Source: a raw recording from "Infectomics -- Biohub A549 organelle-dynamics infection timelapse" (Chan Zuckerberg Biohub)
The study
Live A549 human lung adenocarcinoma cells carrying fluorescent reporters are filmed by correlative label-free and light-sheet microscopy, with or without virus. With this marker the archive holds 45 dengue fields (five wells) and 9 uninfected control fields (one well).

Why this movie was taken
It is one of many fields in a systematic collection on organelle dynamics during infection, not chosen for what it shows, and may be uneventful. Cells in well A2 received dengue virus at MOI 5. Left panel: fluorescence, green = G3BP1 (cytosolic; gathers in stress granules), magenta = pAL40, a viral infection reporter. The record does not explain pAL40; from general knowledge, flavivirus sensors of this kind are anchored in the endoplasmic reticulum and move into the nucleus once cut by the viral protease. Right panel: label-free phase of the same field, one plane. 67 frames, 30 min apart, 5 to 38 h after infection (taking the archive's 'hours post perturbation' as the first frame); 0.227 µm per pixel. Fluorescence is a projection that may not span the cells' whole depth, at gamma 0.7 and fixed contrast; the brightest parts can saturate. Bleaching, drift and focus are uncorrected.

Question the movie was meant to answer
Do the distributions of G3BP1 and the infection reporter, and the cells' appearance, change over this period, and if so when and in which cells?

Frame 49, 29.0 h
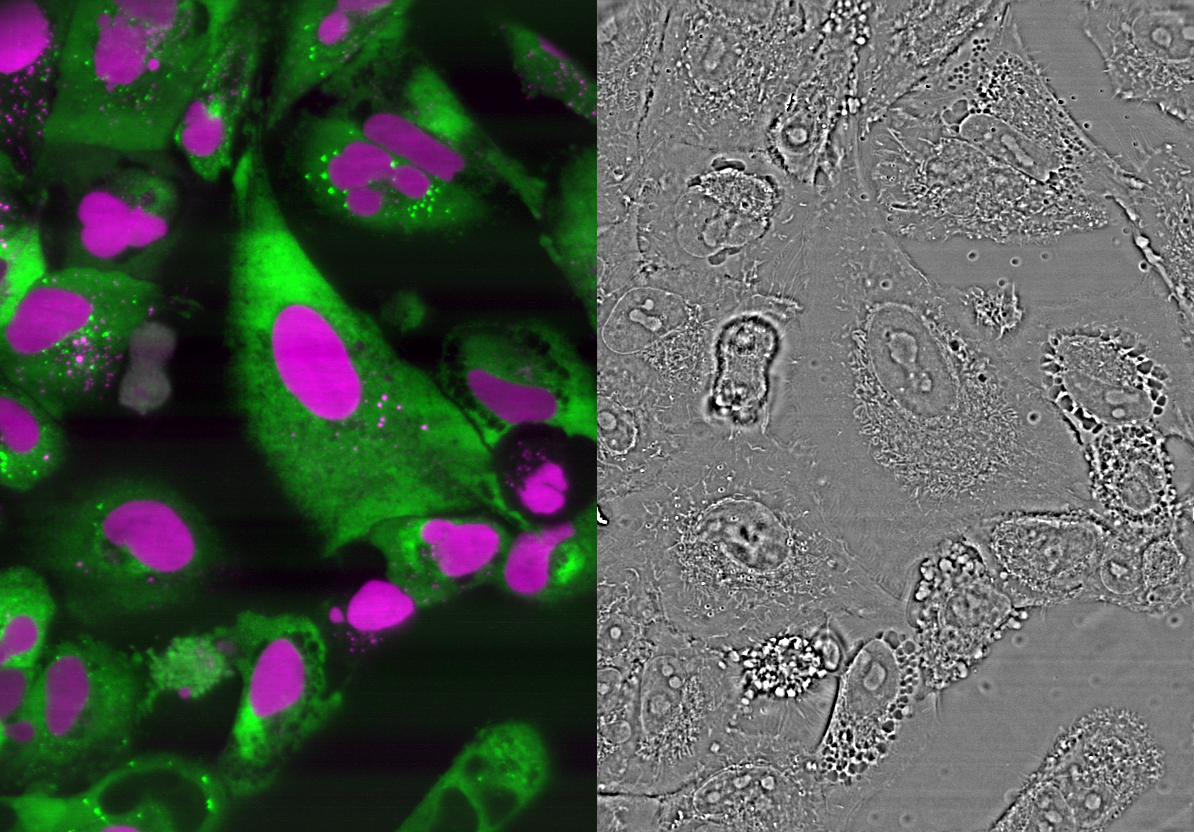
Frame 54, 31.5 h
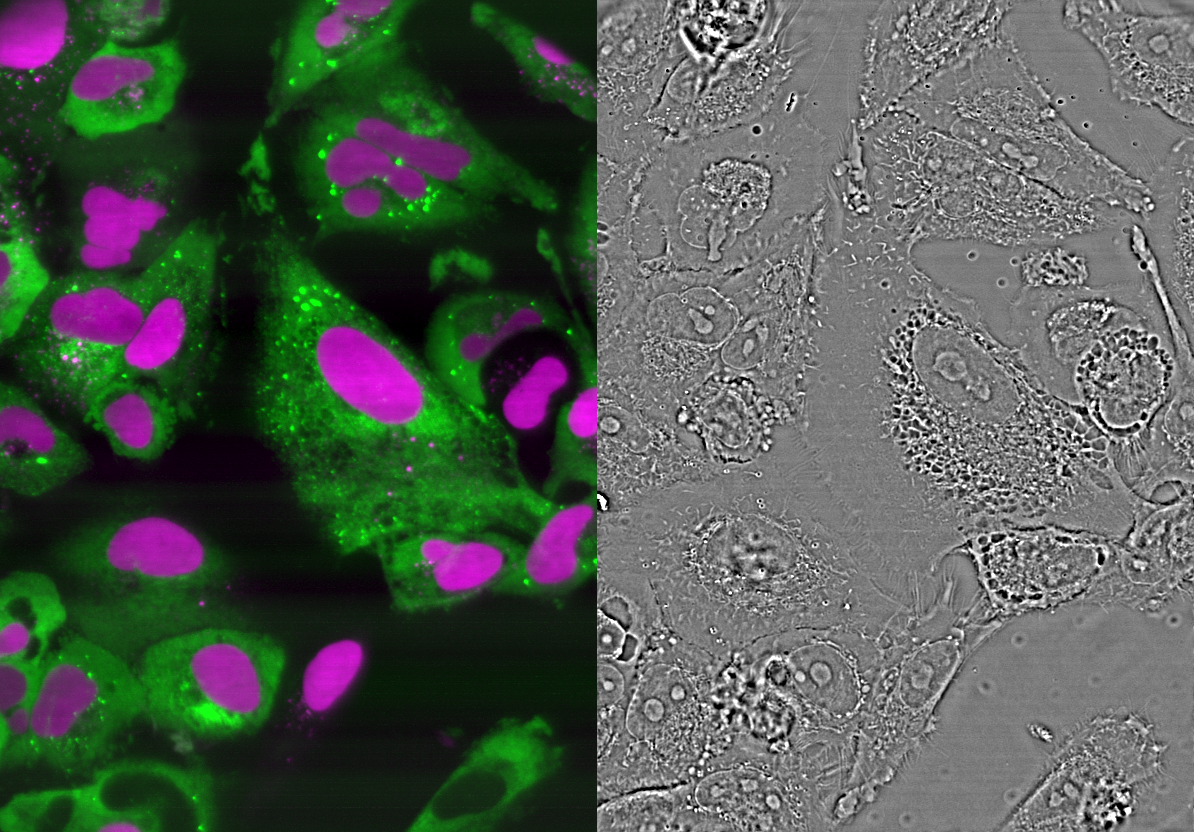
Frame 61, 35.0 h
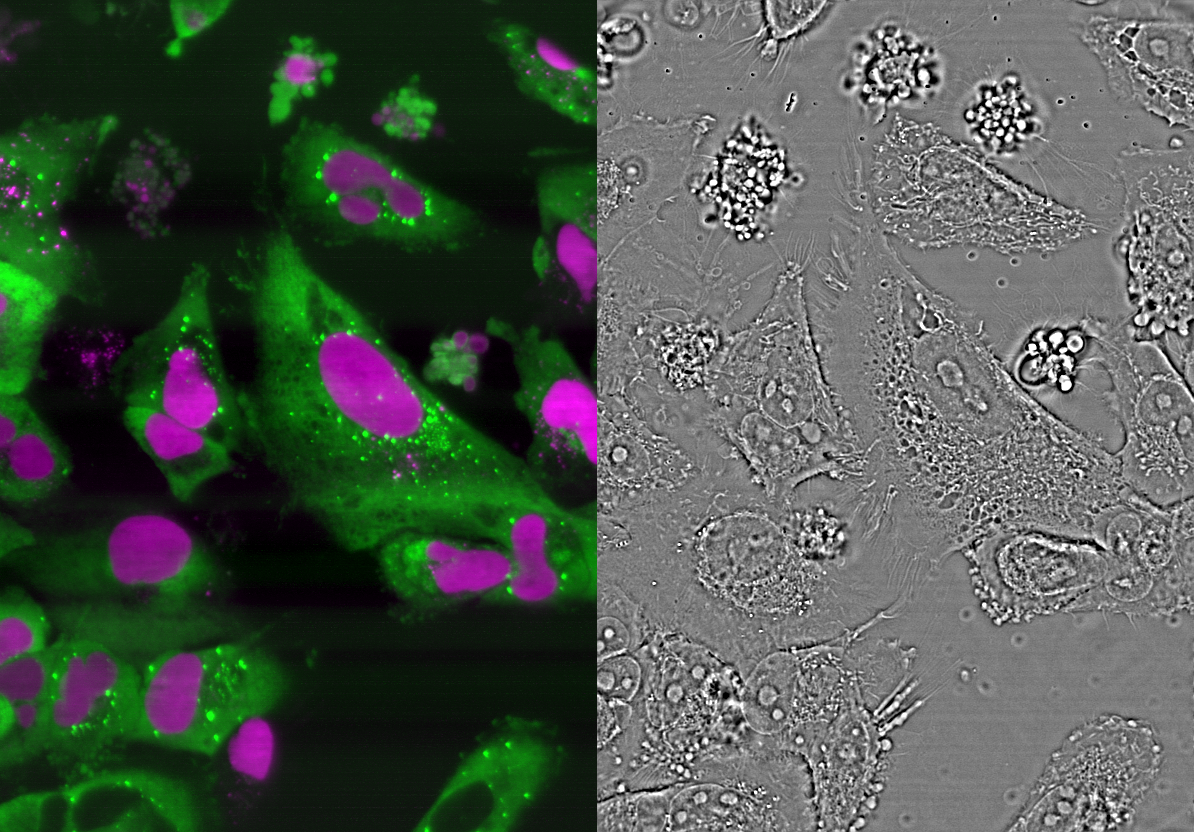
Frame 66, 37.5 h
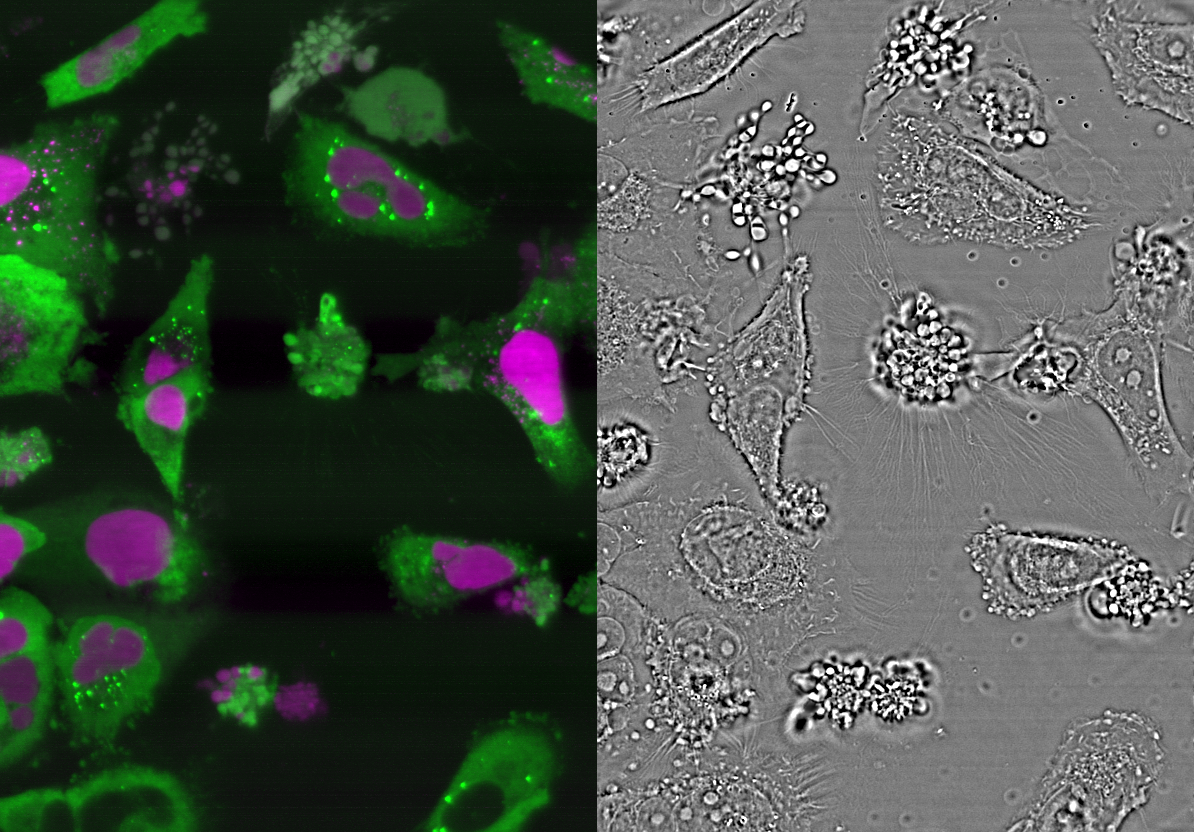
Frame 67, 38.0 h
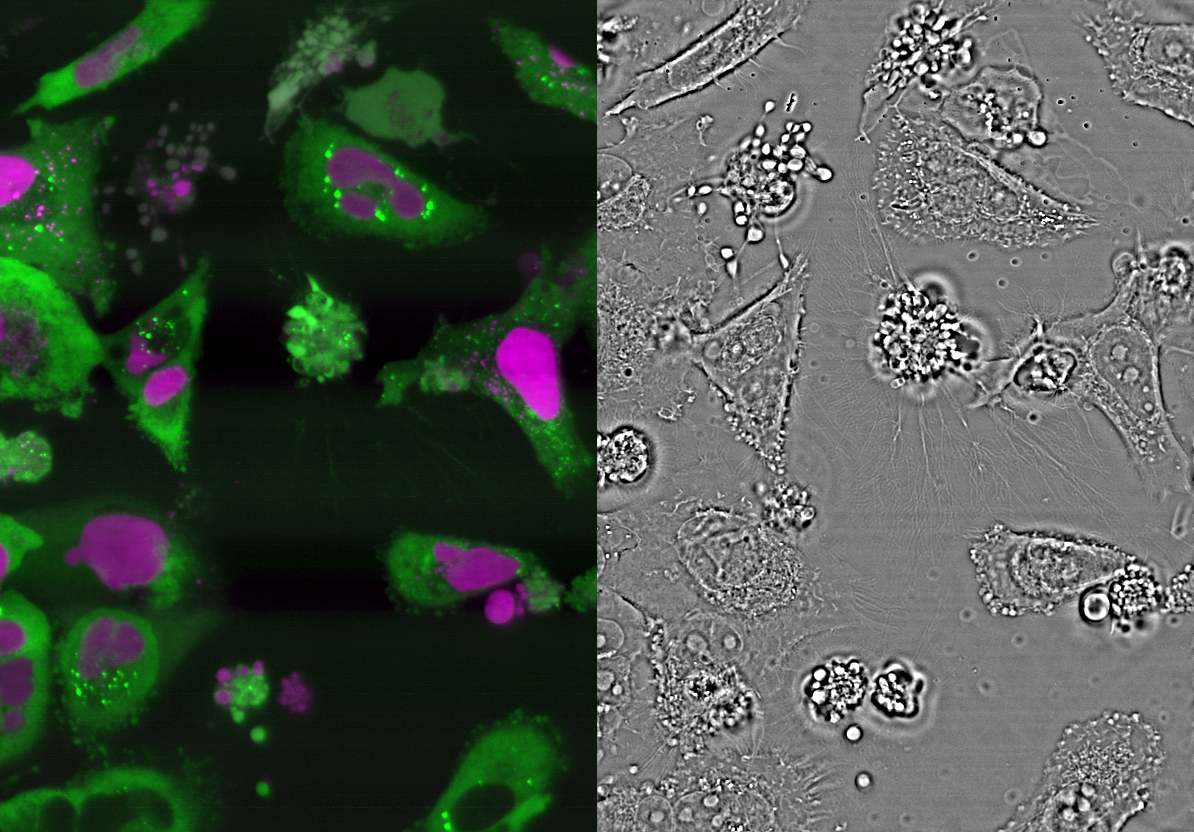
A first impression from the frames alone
Vacuolation comes before a sudden cell-wide burst of G3BP1 foci. Seen: the elongated cell has strong nuclear pAL40 from about 14 h but smooth G3BP1 for about 17 h. Vacuoles fill the area round its nucleus in phase at 31 h while G3BP1 is still smooth. By 31.5 h foci of mixed size dot the whole cytoplasm, and by 33 h they are fewer and nearer the nucleus. The gap-edge cell (vacuoles 28-29 h, G3BP1 clump by 31-31.5 h) and the cell to the right (vacuoles 29 h, foci 31 h per the notes) follow the same order. Inference: loss of ER or endosomal homeostasis, or an osmotic or ionic change, may be the proximal trigger in late infection, with viral RNA only permissive. The remains-bearing cell breaks the order, with foci at 22.5 h and vacuoles at 32.5 h, so there may be two routes to granules.

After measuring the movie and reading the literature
Vacuoles and G3BP1 spots keep no fixed order
Late in dengue infection one large cell filled with clear bubbles just before G3BP1 spots burst across it, but in 14 bubble episodes checked by eye the bubbles came before any spots in only 5, and in 3 cells spots (or a clump) were lost before the bubbles and came back afterwards.

The needed test, blind per-cell scoring over many fields, was not run, and the automatic substitute came out against a fixed order.

The striking event itself is real. In the elongated cell, which carries the nuclear infection reporter, perinuclear vacuoles appear at 30.5-31 h while G3BP1 is smooth, and at 31.5 h foci dot the whole cytoplasm. Spot count goes from 3 to 22 in one interval, one to two frames after the phase texture changes. Foci then increase rather than become fewer.

The general order built on this cell does not hold. The right-hand neighbour had foci and a clump at 25.5-27 h, lost them, vacuolated at 29 h and regained foci at 31 h. The gap-edge cell had its G3BP1 patch before its vacuoles. The cell below vacuolated and made no foci. In 14 episodes from four infected wells, scored by eye and not blind, discrete foci first came with or after vacuoles in 5, were present beforehand in 6 (two weak), were absent on both sides in 2, and 1 was ambiguous. A complete cycle of loss, vacuoles and return was seen in 3 of 14: right cell, k73 in well B2, and the remains cell, where only a clump returned. Five of 14 had no foci after vacuolation, one of them observed almost only while vacuolated.

One regularity survives, weakly. Blob score is low in the 1.5 h before vacuoles: earlier values are higher in 10 of 12 cells and later ones in 11 of 11, more than in random infected cells. Some of those cells had no visible foci, the comparisons share a baseline, and a simpler spot score found no difference between early and during (7 of 13) or after and during (5 of 12), although vacuole walls corrupt scores during vacuolation.

Mechanism is untested. A swelling-and-recovery cycle, suggested by another protein's condensates in osmotic shifts, is disfavoured: G3BP1 intensity does not recover afterwards (3 of 12) and nuclei do not enlarge.

Could the data format produce this? Fluorescence is a projection that may not span the cell, while phase is one plane, so a cell changing height could lose foci or gain vacuoles out of step. In several cells vacuoles are also dark holes in green, which shows they are real, but small foci may be missed. Sampling at 30 min can hide short foci, and strips covered about 4.5 h before vacuoles, so earlier foci may be missed. Neighbours change within 1.5 h of the elongated cell and 10 of 14 vacuole starts fall at 27.5-30.5 h, so a shared disturbance is not excluded.

Oscillating granules in dengue infection and vacuolation in flavivirus infection are each reported or cited. I found no report timing one against the other, in eight searches; the key 2012 paper could not be opened.

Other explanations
1. Vacuoles trigger foci (first reader), about 15%. For: 5 of 14 episodes. Against: foci came first in 6 of 14, and 5 had no foci afterwards. In 27 automatically scored infected cells with both events, first foci were later in 12, earlier in 13, same frame in 2; onsets within 4 frames 4 vs 6.7 expected from shuffling; foci 1-6 frames after vacuoles 3 vs 3.0 expected; r=0.23, p=0.18. That score also fires on blebs, mitosis and dying cells, so it is weak evidence.
2. Independent late events, about 30%. For: the shuffle test. Against: the pre-vacuole dip exceeds random cells, though that null is not movie-matched and includes cells with much higher scores.
3. Swelling then volume recovery, a specific form of the shared change, about 12% within it. For: ring G3BP1 lower during vacuoles than before in 11 of 13, p=0.02. Against: it does not recover afterwards (higher than during in only 3 of 12, p=0.10), as bleaching would give; nuclear area falls rather than rises (larger before in 11 of 13, p=0.07).
4. Geometry or focus, about 15%: a rounding cell may lose sharp foci. Against: nuclei and vacuole outlines stay sharp in green in the right cell and k73.
5. Paraptosis-like vacuolation before death: does not explain k73, k75, k105, k44 and the gap-edge cell, which clear their vacuoles and stay attached.
6. Shared disturbance: not excluded. Ten of 14 vacuole starts fall in frames 46-52 in four wells; near the elongated cell the right neighbour regains foci at 53 and other neighbours vacuolate at 51-56.
7. pAL40 bleed-through: unlikely; red spots were masked in checks.

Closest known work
Nearest opened: PMC5225315 (passages read): no stress granules detectable in dengue-infected Huh7 in their assay; cites Ruggieri 2012 for 'few sporadically oscillating SGs' with dengue. Same: granules that come and go in dengue infection. Different: no link to vacuoles in the passages read. Left as new: only the per-cell timing of foci against vacuoles, with a loss-and-return cycle in 3 of 14 episodes.
PMC3873964 (Ruggieri 2012): tried, not available.
PMC9555206 (passages read): Zika-induced ER-derived vacuoles and paraptosis-like death, citing Monel 2017 (not opened). Same: vacuoles in flavivirus infection. Different: a route to death; no granules in the passages read.
PMC11011872 (passages read): MxA condensates dissolve in hypotonic medium; on return to isotonic medium vacuole-like dilatations form just before condensates reassemble. Similar order; different protein, cause and time scale (minutes).
Abstracts only: PMC9655878 (osmotically regulated MxA condensates, A549), PMC8857493 (flavivirus granule disassembly through VCP), PMC8121593 (vacuolization of monocytic phagocytes on dengue exposure).

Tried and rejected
Automatic onsets in 70 infected and 15 control tracks: vacuole checks of 70 vs 3 of 15, but strips show many are blebs, mitosis, edges or dying cells; kept only as weak evidence. The three control calls were not inspected by eye, because the saved list held infected cells only. Green-hole score missed the elongated cell's vacuoles. Spot scores during vacuolation rejected: k73 scores 22.6 at frame 51 with no foci visible. Swelling by nuclear area and by recovery of G3BP1 intensity: both against. Remains cell had too few frames for the early window in a check. Blind scoring and B3 not done. An earlier draft of this report put the loss-and-return cycle first and omitted the failed intensity recovery; both are corrected here.

